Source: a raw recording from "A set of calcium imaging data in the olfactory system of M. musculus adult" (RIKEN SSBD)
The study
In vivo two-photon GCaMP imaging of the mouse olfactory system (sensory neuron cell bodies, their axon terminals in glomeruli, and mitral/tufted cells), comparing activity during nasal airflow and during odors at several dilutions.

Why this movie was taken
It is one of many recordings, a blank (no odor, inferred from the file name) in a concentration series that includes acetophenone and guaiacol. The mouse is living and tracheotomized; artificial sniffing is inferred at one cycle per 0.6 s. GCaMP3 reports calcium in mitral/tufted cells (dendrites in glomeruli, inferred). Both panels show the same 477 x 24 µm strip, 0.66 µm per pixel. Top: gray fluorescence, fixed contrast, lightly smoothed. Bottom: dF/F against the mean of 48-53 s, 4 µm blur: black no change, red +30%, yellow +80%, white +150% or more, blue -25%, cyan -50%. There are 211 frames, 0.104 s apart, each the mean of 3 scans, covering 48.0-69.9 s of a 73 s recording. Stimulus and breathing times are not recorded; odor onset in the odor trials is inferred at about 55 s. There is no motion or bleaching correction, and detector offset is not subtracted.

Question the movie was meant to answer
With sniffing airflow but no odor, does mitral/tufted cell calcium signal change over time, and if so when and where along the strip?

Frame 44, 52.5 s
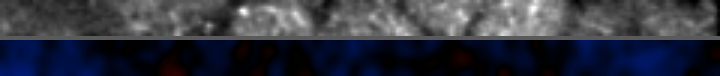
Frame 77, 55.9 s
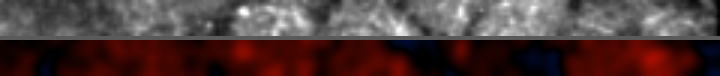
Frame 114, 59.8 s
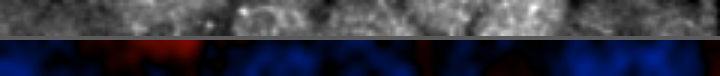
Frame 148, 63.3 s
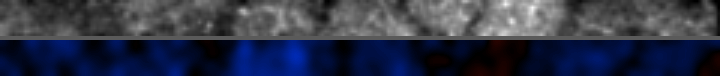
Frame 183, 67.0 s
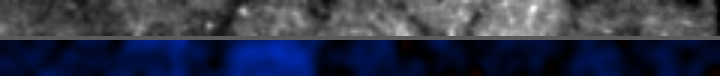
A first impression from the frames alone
Two unusually broad, strong sniff pulses with similar maps bracket the divided state. Seen: the pulse at 55.7-55.9 s and the pulse at 61.7-61.8 s are the two broadest strong events among the sampled frames. Both light the pair most strongly, plus the rounded and large glomeruli and the same edge of the middle glomerulus, while the brightest glomerulus is flat or slightly low. They are about 6 s apart, close to ten inferred sniff cycles, and the opposed level change lies between them. Inference: an odor trace alone predicts one onset and one offset, not necessarily the same excitatory map at both. A pressure or flow transient at valve opening and closing, sensed by mechanosensitive olfactory neurons, could give such a matched pair. Rebound from inhibition is an alternative for the second pulse only.

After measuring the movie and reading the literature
Two matched sniff pulses bracket a blank-trial response
In one trial labelled no-odor, two unusually strong and similar sniff-locked pulses ten sniffs apart enclose a weak odor-like response; the second looks like the return from suppression also seen when acetophenone ends (2 of 2 trials), while the first is unexplained and the stimulus behind it is untested.

What cannot be tested comes first: there is one blank, and no valve, pressure or breathing record. The cause of its two pulses is therefore inferred.

This trial is labelled as having no odor, so the olfactory bulb should show only the small pulse that each artificial sniff produces. Two of 36 sniffs, at 55.7-55.8 s and 61.7-61.8 s, have the largest strip-wide rise. Both light a far-end pair of glomeruli most, with the rounded glomerulus and the one at x 330-405, and leave the brightest flat. Their maps are among the most alike of all sniff pairs (r 0.78-0.91 in 6 of 6 windows), but the pair carries much of this; without it the match is weak to moderate, and in another window other sniffs match each one better. They are not notably broad. Movement is negligible, and frame averaging cannot produce them.

A pressure jolt from the valve opening and closing does not gain support. In 2 of 2 acetophenone trials the same pair is suppressed from 55.1 s and then makes its largest one-sniff rise of the trial at 61.1-61.2 s; it clearly overshoots ordinary sniffs in only 1 of 2. The blank does the same: the pair sinks below every no-stimulus window measured, then rises at 61.7 s, with the same ten-sniff spacing, one sniff later. The pair's part of the second pulse is thus best read as release from suppression. The accompanying rise in the rounded and x 330-405 glomeruli is not explained by this.

The first pulse has no match in 2 of 2 acetophenone trials. The pair's pulses were growing from 53.3 s, four sniffs earlier, and a similar growth occurs in 1 of 2 guaiacol trials. The x 330-405 glomerulus shows no unusual pulse at the start or end of 2 of 2 guaiacol trials, but has equally large spontaneous ones in guaiacol 1:2700. The first pulse may be the first sniff of a weak stimulus added to a spontaneous run.

What the stimulus was is unresolved. The pair's suppression points towards acetophenone, but strongly acetophenone-driven glomeruli stay quiet, the pattern within x 90-320 disagrees, and suppression deepens slowly instead of at once.

Rebound after inhibition is already known in tufted cells (cited in PMC8127944). What remains is a single blank that behaves like a weak odor trial. The probable source paper could not be read. More blanks with nasal pressure and an odor sensor at the nose would decide.

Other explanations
1. Valve pressure or flow transient at opening and closing (about 10-15%). Needed tests: valve and nasal pressure records, more blanks; none can be run. For: similar maps ten sniffs apart, and rises in the rounded and x 330-405 glomeruli at both. Against: both pulses keep the ordinary sniff phase; the pair grows four sniffs before; 0 of 2 acetophenone trials show an onset pulse in the pair (odor suppression could hide it); in 2 of 2 guaiacol trials the non-responding x 330-405 glomerulus shows only 0.02-0.18 at on and off (blank 0.34, 0.24), although it has spontaneous pulses of 0.40 and 0.32 in guaiacol 1:2700.
2. Spontaneous coincidence, first pulse only (about 35%). For: pair pulses also grow before onset in 1 of 2 guaiacol trials (1:300: 0.18, 0.27, 0.31, the last perhaps already with odor); the rounded glomerulus has a spontaneous four-sniff rise at 50.4-52.2 s. Against: z 10.5 and coincidence with the state change.
3. Change of sniff depth or flow (about 10%). For: several glomeruli rise together. Against: brightest and left glomeruli do not rise unusually. No breathing record.
4. Motion, focus or frame averaging (under 3%). Shifts at most 0.2 px; sampling alone gives 0.092-0.111.
5. Rebound for the first pulse: excluded; the pair was not suppressed before it.

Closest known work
Nearest opened: PMC8127944 (passages): mitral/tufted glomerular imaging; it extends its response window 1 s past odor end because inhibition can cause excitatory rebound in tufted cells, citing Cavarretta 2018. Same: post-suppression rebound. Differs: plumes, wide-field imaging, no blank-trial event. What is left as new is only that a trial labelled blank shows it, with a matching pulse ten sniffs earlier (n = 1).
PMC8059884 (passages opened): suppressive mitral/tufted responses nearly always accompany suppressed glutamate input; cites Balu and Strowbridge 2007 on mitral rebound discharge. Differs: no matched on/off pulses in passages read.
PMC11908152 (passages opened): suppressed mitral/tufted glomeruli in concentration series. Differs: awake mice; no offset pulse in passages read.
PMC12506969 (passages opened): airflow sensing in the bulb; describes Iwata 2017 as glomerulus-specific, sniff-driven mechanosensory oscillation. Differs: no valve-edge response in these passages.
PMC3578271 (not opened, abstract): juxtaglomerular neurons code odor onset and offset. Differs: other cell class.

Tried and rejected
Broadness as the distinguishing feature: rejected; width 0.32 s against 0.285 s median, five sniffs wider. Map match as a window artefact: six windows, high in all with the pair, weak to moderate without it. Clear overshoot at acetophenone offset as a 2 of 2 result: narrowed to 1 of 2; only the rise from suppression holds in both. Sampling beat between frames and sniffs: simulated, far too small. Sustained state as spontaneous drift: outside 77 of 77 windows, which overlap and so are not independent. Plain acetophenone carry-over as a full explanation: weakened by the map outside the pair. Valve transient in non-responding glomeruli of guaiacol trials: not found, while the same measure found the blank and spontaneous pulses. Mouse4_5 could not be opened. Searches for the source paper, valve artefacts and mechanosensitivity gave no direct match.

